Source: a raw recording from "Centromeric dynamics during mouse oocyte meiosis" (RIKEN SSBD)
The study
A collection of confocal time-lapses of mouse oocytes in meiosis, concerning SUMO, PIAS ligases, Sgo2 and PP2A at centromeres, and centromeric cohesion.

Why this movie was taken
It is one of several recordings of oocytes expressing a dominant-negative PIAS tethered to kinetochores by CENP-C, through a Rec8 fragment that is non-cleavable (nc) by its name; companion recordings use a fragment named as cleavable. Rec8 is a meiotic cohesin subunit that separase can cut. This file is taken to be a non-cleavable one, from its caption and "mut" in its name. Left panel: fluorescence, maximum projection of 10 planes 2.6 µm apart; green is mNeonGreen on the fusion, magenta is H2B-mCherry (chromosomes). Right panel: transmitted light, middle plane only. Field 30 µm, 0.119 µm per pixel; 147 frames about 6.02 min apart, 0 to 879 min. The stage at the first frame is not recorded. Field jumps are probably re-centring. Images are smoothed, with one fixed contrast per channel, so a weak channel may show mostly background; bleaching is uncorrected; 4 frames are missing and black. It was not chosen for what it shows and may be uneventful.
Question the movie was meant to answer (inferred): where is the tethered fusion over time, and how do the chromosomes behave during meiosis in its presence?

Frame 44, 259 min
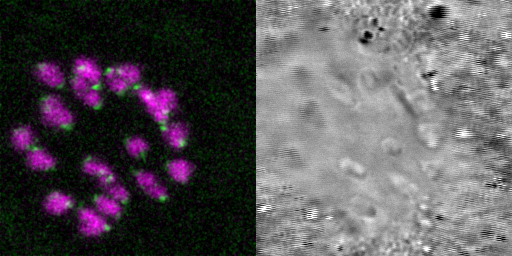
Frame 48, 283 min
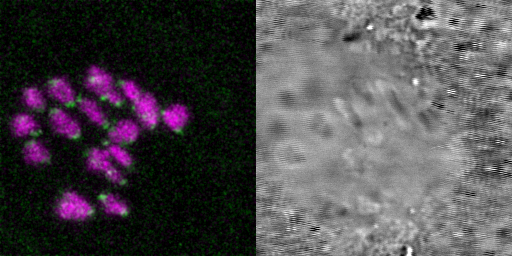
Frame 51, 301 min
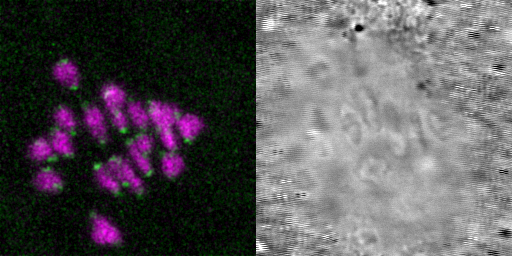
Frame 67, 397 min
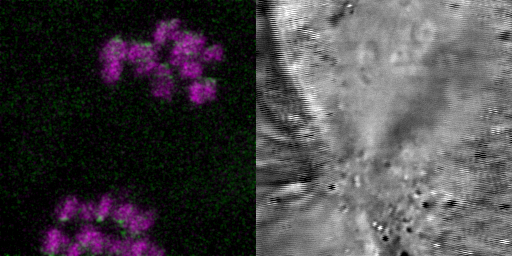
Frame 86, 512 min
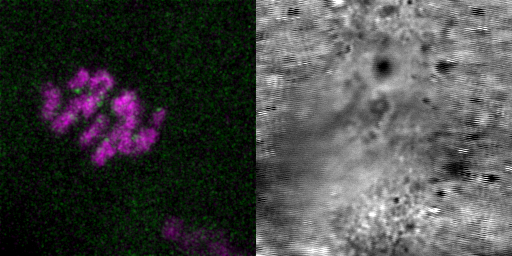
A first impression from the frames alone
The fusion surges onto chromosomes between the two divisions and leaves as meiosis II begins. Seen: at 397 min foci are weak; at 421-452 min the compact chromosomes carry bright foci and a broad fusion signal; by 476 min both are weak. My measured gain is roughly threefold, more than H2B compaction accounts for. Bleaching cannot make a signal rise. Known: CDK1 activity dips between the divisions. Inference: chromatin or CENP-C binding by the fusion is limited by CDK1 phosphorylation. Residual crowding in projection, depth change, or new protein synthesis are alternatives.

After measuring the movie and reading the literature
Tethered SUMO-ligase fusion coats chromosomes between the divisions
In three of four mouse egg cells carrying an uncuttable engineered centromere protein, the protein spread over the whole chromosome mass for roughly an hour between the two meiotic divisions and then left as the second began; why is untested.

What could not be tested comes first: no z stack, no inert green marker and no CDK1 perturbation were available, so a true three-dimensional ratio and the mechanism are open.

The observation holds in this oocyte. Late in meiosis I the fusion sits in small kinetochore foci. After anaphase I, as the retained chromosomes pack together, green spreads over the whole mass. Fusion relative to H2B goes from 0.15 to 0.43, with a peak of 0.47, and is back at 0.19 two frames after the last high frame, as the chromosomes individualise for meiosis II. Green per chromosome set rises 3.4-fold and H2B 1.2-fold. The coat rises six-fold relative to H2B; the foci only about 1.4-fold.

Could projection make this? Partly. Shrinking the metaphase set alone leaves the ratio flat, but overlaying pieces by maximum, to mimic chromosomes stacked in depth, raises it to about 0.20 and the coat to 0.09. The observed values are far above in the main movie and clearly above in L10 and L14. In the two cleavable oocytes they are barely above. The fourth non-cleavable oocyte, L26, has strong cytoplasmic green and no measurable coat. So the count is 3 of 4 non-cleavable oocytes, and 0 of 2 cleavable ones clearly. In L10 and L14 H2B per set fell somewhat, which exaggerates the ratio, though green per set still rose 1.9- and 1.5-fold. The return to baseline is clean in main and L10 only.

The cause is untested. The same fusion also coats chromatin just after nuclear envelope breakdown and leaves the arms over hours while foci persist, in main and in cleavable L46. Two such windows fit chromatin binding that is weak in M phase, and Repo-Man, which goes to bulk chromatin when CDK1 phosphorylation is lost, is the nearest precedent I opened (PMC3480639). Against CDK1: it was not measured, the early coat may be a redistributing pool, polar-body chromatin shows little green, and from memory CDK1 promotes CENP-C's binding to CENP-A. SUMO conjugates recruiting the PIAS part are a serious alternative. The weaker cleavable surge would suggest that an intact link to CENP-C matters, but numbers and expression differ too much to claim it.

The likely source, Ding et al. 2018, was not readable; a citing paper confirms it and the PIAS requirement after anaphase I. From memory it reports PIAS and SUMO2/3 near centromeres at this stage, so a surge is largely expected. What remains new is that it is chromosome-wide and reverses quickly, a caution for a tether assumed to stay at kinetochores.

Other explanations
1. Residual crowding or depth overlap in projection: contributes everywhere; could explain most of the cleavable rises (2 of 2), but not the 3 clean non-cleavable ones. As the whole cause in main, about 8%; the simulation is crude and has no real z data.
2. Red signal lost rather than green gained: H2B per set rises 1.2-fold in main but falls to 0.91 in L10 and 0.80 in L14; green per set rises 3.4, 1.9 and 1.5-fold (from a check sums). So part of the L10 and L14 ratio is red loss; green still rises. About 5% as the whole cause.
3. New synthesis of fusion: may feed the rise, cannot explain the quick fall. About 7%.
4. Display clipping of weak green: zero-pixel fraction moves in opposite directions in main and L14 while both ratios rise. About 3%.
5. SUMO conjugates rising on chromosomes after anaphase and binding the PIAS part, without CDK1 acting on the fusion: about 25%; would sit with the PIAS/SUMO enrichment recalled from Ding 2018.
6. A tether-driven artefact of overexpression: fusion in excess of CENP-A sites spills onto general chromatin whenever binding is permitted. Compatible with the main explanation, not separable here.

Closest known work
Nearest opened: PMC3480639. Repo-Man moves abruptly to bulk chromatin at anaphase onset when CDK1 phosphorylation is lost. Same: bulk-chromatin gain at M-phase exit. Different: other protein, somatic cells, mechanism tested there. Left as new: this PIAS-CENP-C fusion does it in oocytes between divisions and reverses without interphase.
Ding 2018 (no PMC copy found, not opened): same stage and probably same constructs; from memory concerns PIAS near centromeres.
PMC12436617 (opened): cites Ding 2018 for PIAS/SUMO after anaphase I and discusses partial CDK1 decline between divisions; does not report this fusion in the passages read.
PMC10721191 (opened): Drosophila CENP-C loads in anaphase/G1 and, by CDK1, in prophase; centromeric.
PMC2652116 (opened): many centromere proteins leave at telophase I in mouse spermatocytes and reload in interkinesis; opposite direction.
PMC8629431 (opened): CENP-C DNA-binding sequence as a tether in mouse oocytes; no such surge in passages read.
PMC7617652 (opened): human SGO2; no relevant surge in passages read.
PMC4268692 (abstract only): SUMO conjugates on C. elegans mitotic chromosomes fall in anaphase; opposite direction.
PMC4703885 (abstract only): Repo-Man phosphatase switch.

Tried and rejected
Simple in-plane compression left the ratio unchanged and first looked decisive, but it does not model depth overlap; the maximum-overlay version does raise the ratio, and removed the cleavable movies from the count of clear repeats.
Green at matched projected H2B: inflated by compression (12.5 -> 34 of 62 in main), rejected as proof.
Focus/broad split by grey opening: biased by crowding, replaced by the 25th percentile.
Polar-body chromosomes: little green in prometaphase II (main -0.07 to 0.16), not supporting simple low-CDK1 logic, but dim, small and at the field edge.
Sister sets at anaphase, main frame 67: equal (0.21, 0.22), no asymmetry at that time.
Cleavable against non-cleavable as a test of the responsible part: too few, unequal expression.

